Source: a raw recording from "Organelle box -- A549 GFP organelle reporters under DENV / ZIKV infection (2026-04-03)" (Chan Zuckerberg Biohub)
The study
Live A549 human lung adenocarcinoma cells, each well carrying one GFP-tagged organelle marker, were imaged in 3D every 6 h on a spinning-disk confocal under four conditions: two uninfected replicate wells, dengue-virus-infected and Zika-virus-infected.

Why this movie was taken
It is one field of the dengue well C1 in a collection made to record organelles with and without infection; it was not chosen for what it shows. With this marker there are 8 dengue fields (C1), 9 Zika fields (D1) and 18 uninfected fields (A1, B1). Left panel: GFP-tagged LAMP1, a lysosome marker, as a maximum projection that may not span the cells' whole depth, shown with gamma 0.7; the brightest parts can saturate. Right panel: label-free phase of the same field, one plane. No channel reports which cells are infected. Scale 0.352 µm per pixel. Only 4 frames, at 0, 6, 12 and 18 h after the first; filming began a few hours after virus was added, dose not given. Cells can move, divide or detach unseen between frames. Contrast is fixed; bleaching, drift and focus are uncorrected. Fields of one well may overlap and are not independent replicates.

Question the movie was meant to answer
Do the amount, brightness or distribution of LAMP1 signal, or the cells' shape and number, change over 18 h in a dengue-exposed well, and does any change differ from uninfected wells?

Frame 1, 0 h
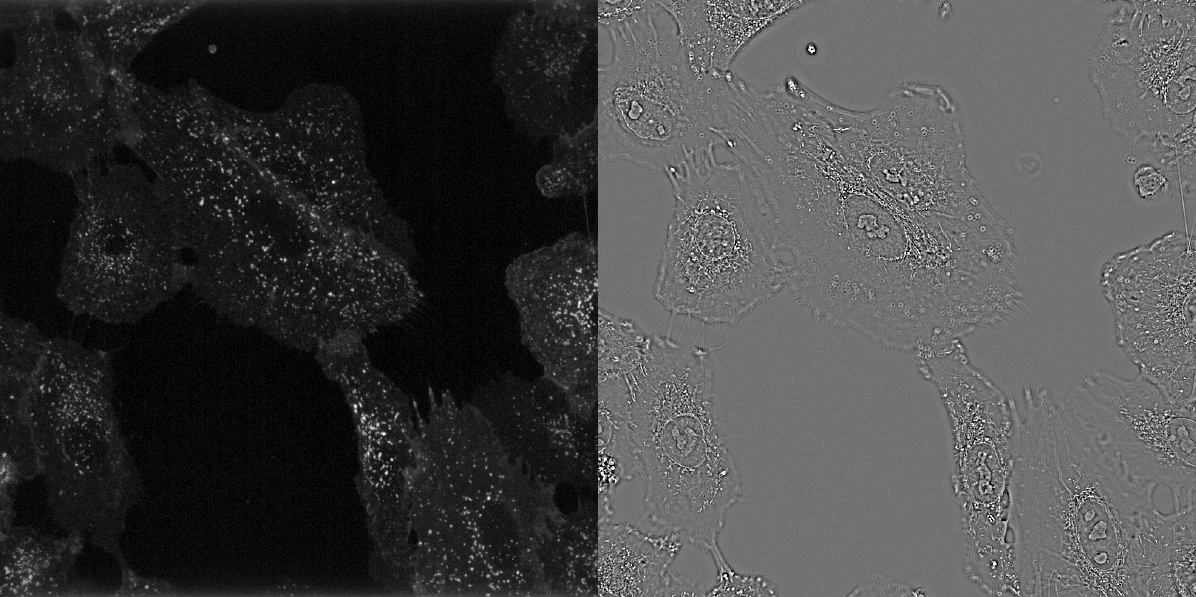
These A549 cells carry GFP-tagged LAMP1, a glycoprotein of the late endosome and lysosome membrane. New LAMP1 travels from the ER through the Golgi to these compartments, partly by way of the cell surface (PMC13193097). Motors on microtubules then spread lysosomes outward or gather them near the nucleus, according to nutrients and signalling. Dengue meets this system early: in other work the virus enters by endocytosis, fuses from acidified late endosomes (PMC2951369), then replicates on remodelled ER membranes and alters autophagy. The experiment asks whether lysosome amount or placement follows, though nothing here reports which cells are infected.

A few hours after virus addition, the cells look healthy: flat, sparse, with clear nuclei and nucleoli, ruffled or spiky margins and thin fibres linking neighbours. Their lysosomes appear as discrete puncta whose arrangement already varies. The large central area is probably two overlapping cells, because a continuous LAMP1 seam, like those where other neighbours meet, runs between its two nuclei; both cells disperse their lysosomes almost to the edge. The left neighbour keeps them around the nucleus; the narrow cell below packs in brighter ones, probably partly because it is thicker. The faint haze across cell bodies and edges probably includes surface LAMP1 and unresolved vesicles. This variety is the baseline, and cannot be attributed to dengue.

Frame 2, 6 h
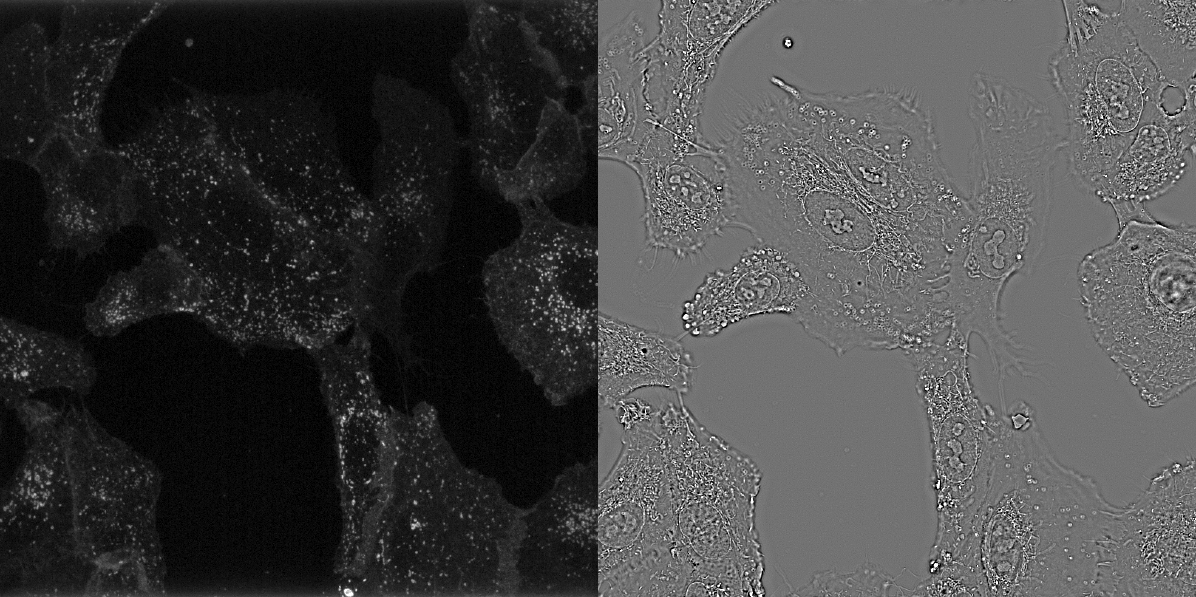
The cells spend these 6 h mainly migrating and reshaping, and their lysosomes are carried along and rearranged. A newcomer has wedged itself beside the large central area, with a broad, thin lamella ahead and fine fibres trailing to the cell below. It probably crawled in that direction, and its lysosomes cluster between nucleus and lamella, as fits microtubules organised toward the front. To the left, the former neighbour cannot be traced with confidence: two smaller cells now lie nearby, through migration or an unseen division.

The two central nuclei stay about 20 µm apart with the LAMP1 seam still between them, which supports two closely apposed cells rather than one binucleate cell. Their lysosomes remain dispersed but now also crowd the lower margin, perhaps by outward transport or because that edge pulled in and thickened. The cell at the right edge surrounds its nucleus with lysosomes. No general LAMP1 rise, collapse toward nuclei or widespread cell death appears; puncta stay near 5 to 6 per 100 µm² of cell. The mixed local changes fit ordinary motility, and cells in uninfected wells move and remodel just as much over the same interval, so nothing here points to dengue.

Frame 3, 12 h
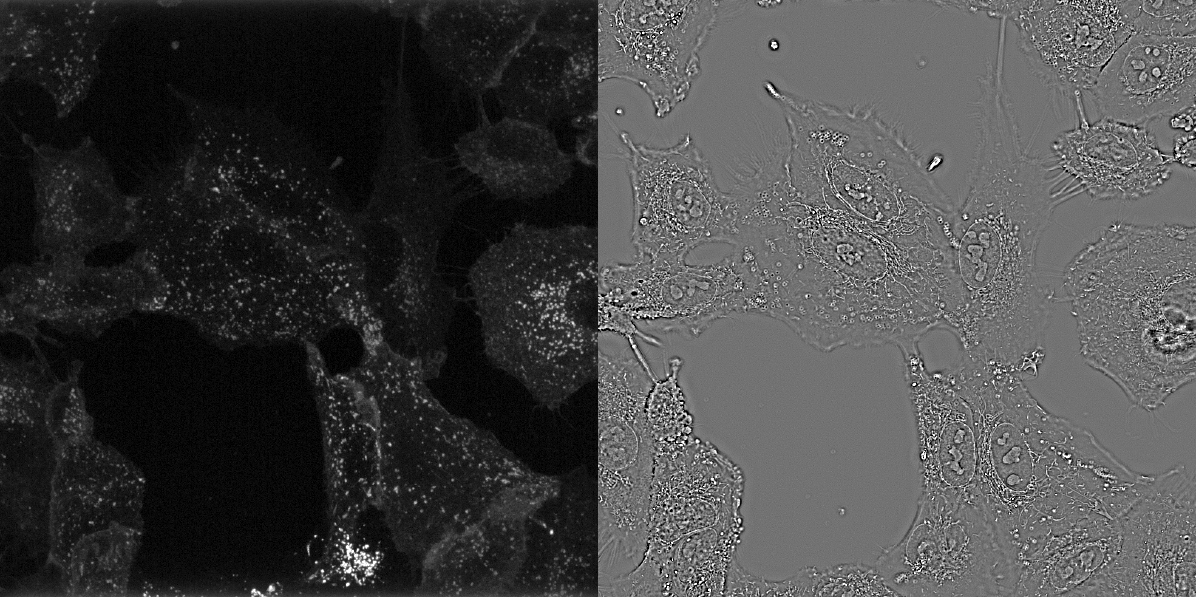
A cell with an exceptionally bright lysosome-like cluster is moving in from the lower border. Its edge was probably already glimpsed there at 6 h as one intense spot, so this is more likely arrival than sudden build-up. In phase, a spread cell with an intact nucleus lies at that spot, so the signal is probably not from a corpse. The rest of that cell has less LAMP1 haze than its neighbours, which argues against simple high reporter expression. Clustered or swollen lysosomes, or autofluorescent storage material in a poorly expressing cell, fit better. Infection is not needed to explain it, because uninfected wells contain similar cells; saturation hides individual vesicles.

Elsewhere the cells keep remodelling. The large triangular cell sends lysosomes into its drawn-out tip and along its margin, as fits transport on microtubules aligned with the new axis, and lysosomes crowd the strip that joins it to the central area beside a small open gap. The newcomer's broad lamella has become a long thin process while its body spreads the opposite way, with lysosomes now on that side; it has probably repolarised. A compact cell at upper right bristles with fibres, perhaps while retracting. The right-edge cell stays perinuclear and the central area dispersed, so no field-wide LAMP1 shift accompanies virus exposure.

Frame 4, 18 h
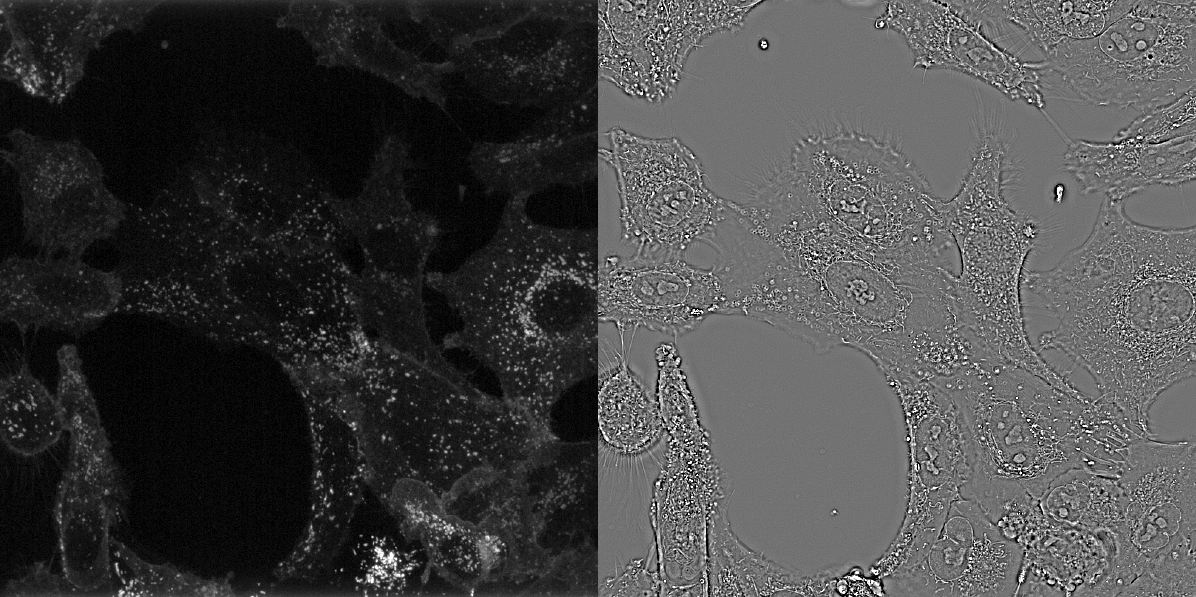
The cells keep crawling and joining up. The right-edge cell has spread inward until it meets the triangular cell, and its lysosomes now ring part of a plainly visible nucleus while others scatter outward. This keeps its earlier perinuclear pattern. The gap below the central area has closed, and the lysosomes that already crowded its edge now lie across the junction. The lower central cell has moved toward that junction, so the two central nuclei are about 30 µm apart instead of 22. The newcomer has shortened its long process and become compact and granular, with retraction fibres at its tip.

The very bright lysosome cluster stays beside an intact nucleus, so its cell has probably survived rather than collapsed. Nearby, a compact, granular cell now holds a bright lysosome band; contraction and thickening, arrival or infection could each explain it. The upper-left cell gathers brighter lysosomes into its tip. At lower left a round cell bristles with retraction fibres, perhaps entering mitosis or detaching, but no chromosome plate is clear; the cell beside it has narrowed to a spindle.

Over 18 h, changes remain cell by cell, with no uniform LAMP1 shift or widespread death. Uninfected wells show the same kinds of change, and without infection labels none can be assigned to dengue.

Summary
LAMP1 sits in the membranes of late endosomes and lysosomes, so its puncta show where these organelles collect as the cells migrate and change shape. Microtubule motors, not imaged here, are known to move them toward or away from the nucleus. At 0 h neighbouring cells already differ: lysosomes are dispersed through the central area, perinuclear in its left neighbour and densely packed in the narrow cell below. A LAMP1 seam between its two nuclei shows that the central area is probably two overlapping cells. By 6 h cells have moved, a newcomer has joined the central area, and lysosomes crowd the central area's lower margin. At 12 h the triangular cell has lysosomes along its drawn-out shape, the newcomer has reshaped, and an intensely bright cluster has entered from below. At 18 h the right-edge cell meets its neighbours while keeping a perinuclear lysosome ring, the gap below the central area has closed, the central nuclei have moved apart (about 20 to 30 µm), the newcomer has compacted, and a spiky round cell lies at lower left. Most cells remain attached, with intact nuclei.

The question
The movie answers this partly. LAMP1 distribution and cell shape change cell by cell, with no uniform redistribution or widespread death. Puncta density (5.7 per 100 µm² of cell at 0 h, 5.6 at 18 h) and median haze hold steady. Total punctate signal rises about 27%, but the bright cluster and the compact granular cell account for all of it; without them it changes by about 3%. The central area dims locally: its haze falls by nearly half while the field's median does not, so uniform bleaching is an unlikely cause, though thinning or local focus could contribute. About 12 nuclei can be counted by eye at 0 h and about 20 at 18 h, and cells cover more of the field (about 62% to 77%), but entry and division cannot be separated. Three uninfected fields show the same mixture of dispersed and perinuclear lysosomes, the same remodelling and similar bright clusters; two fill to about 96% coverage and one to 84%. Two other fields of the dengue well end at 82% and 98%, so this field's slower filling is not a property of the well. Puncta density falls 11–37% in the uninfected fields and 1–17% in the three dengue fields, with overlap. No dengue effect is evident, but infection is unmarked, fields are few and not independent, and infection may still be early in many cells.

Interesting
1. The bright cluster (12 and 18 h) lies beside an intact nucleus in a cell with less haze than its neighbours, so simple high expression is unlikely. Uninfected wells contain the same kind of cell, in one field from the first frame, so it is probably a variant of this culture rather than a dengue response. Tight lysosome gathering, undigested autofluorescent material or engulfed debris could explain it. Confidence: high for the cluster and its presence without virus, low for the cause. Test: unlabelled parental cells, LAMP1 and dengue antigen staining, and unsaturated 3D imaging.

2. The central cells lose LAMP1 haze and become sparser in puncta (about 7.3 to 5.5 per 100 µm²) while the rest of the field does not. In the upper cell most of the fall in puncta density had happened by 6 h. Lysosomes may have moved to the lower junction, or the overlapping cells may have slid apart. Confidence: moderate for the dimming, low for the cause. Test: a membrane marker and imaging every few minutes.

3. Lysosomes crowd the junction below the central area at 18 h, where phase shows granular vesicles, but they were already crowded beside the open gap at 12 h. This weakens recruitment by contact as the trigger; thickness, or transport into an advancing tip, would do. Confidence: high for crowding, low for recruitment. Test: normalise to cell thickness and compare contacted with free edges in infected and uninfected wells.

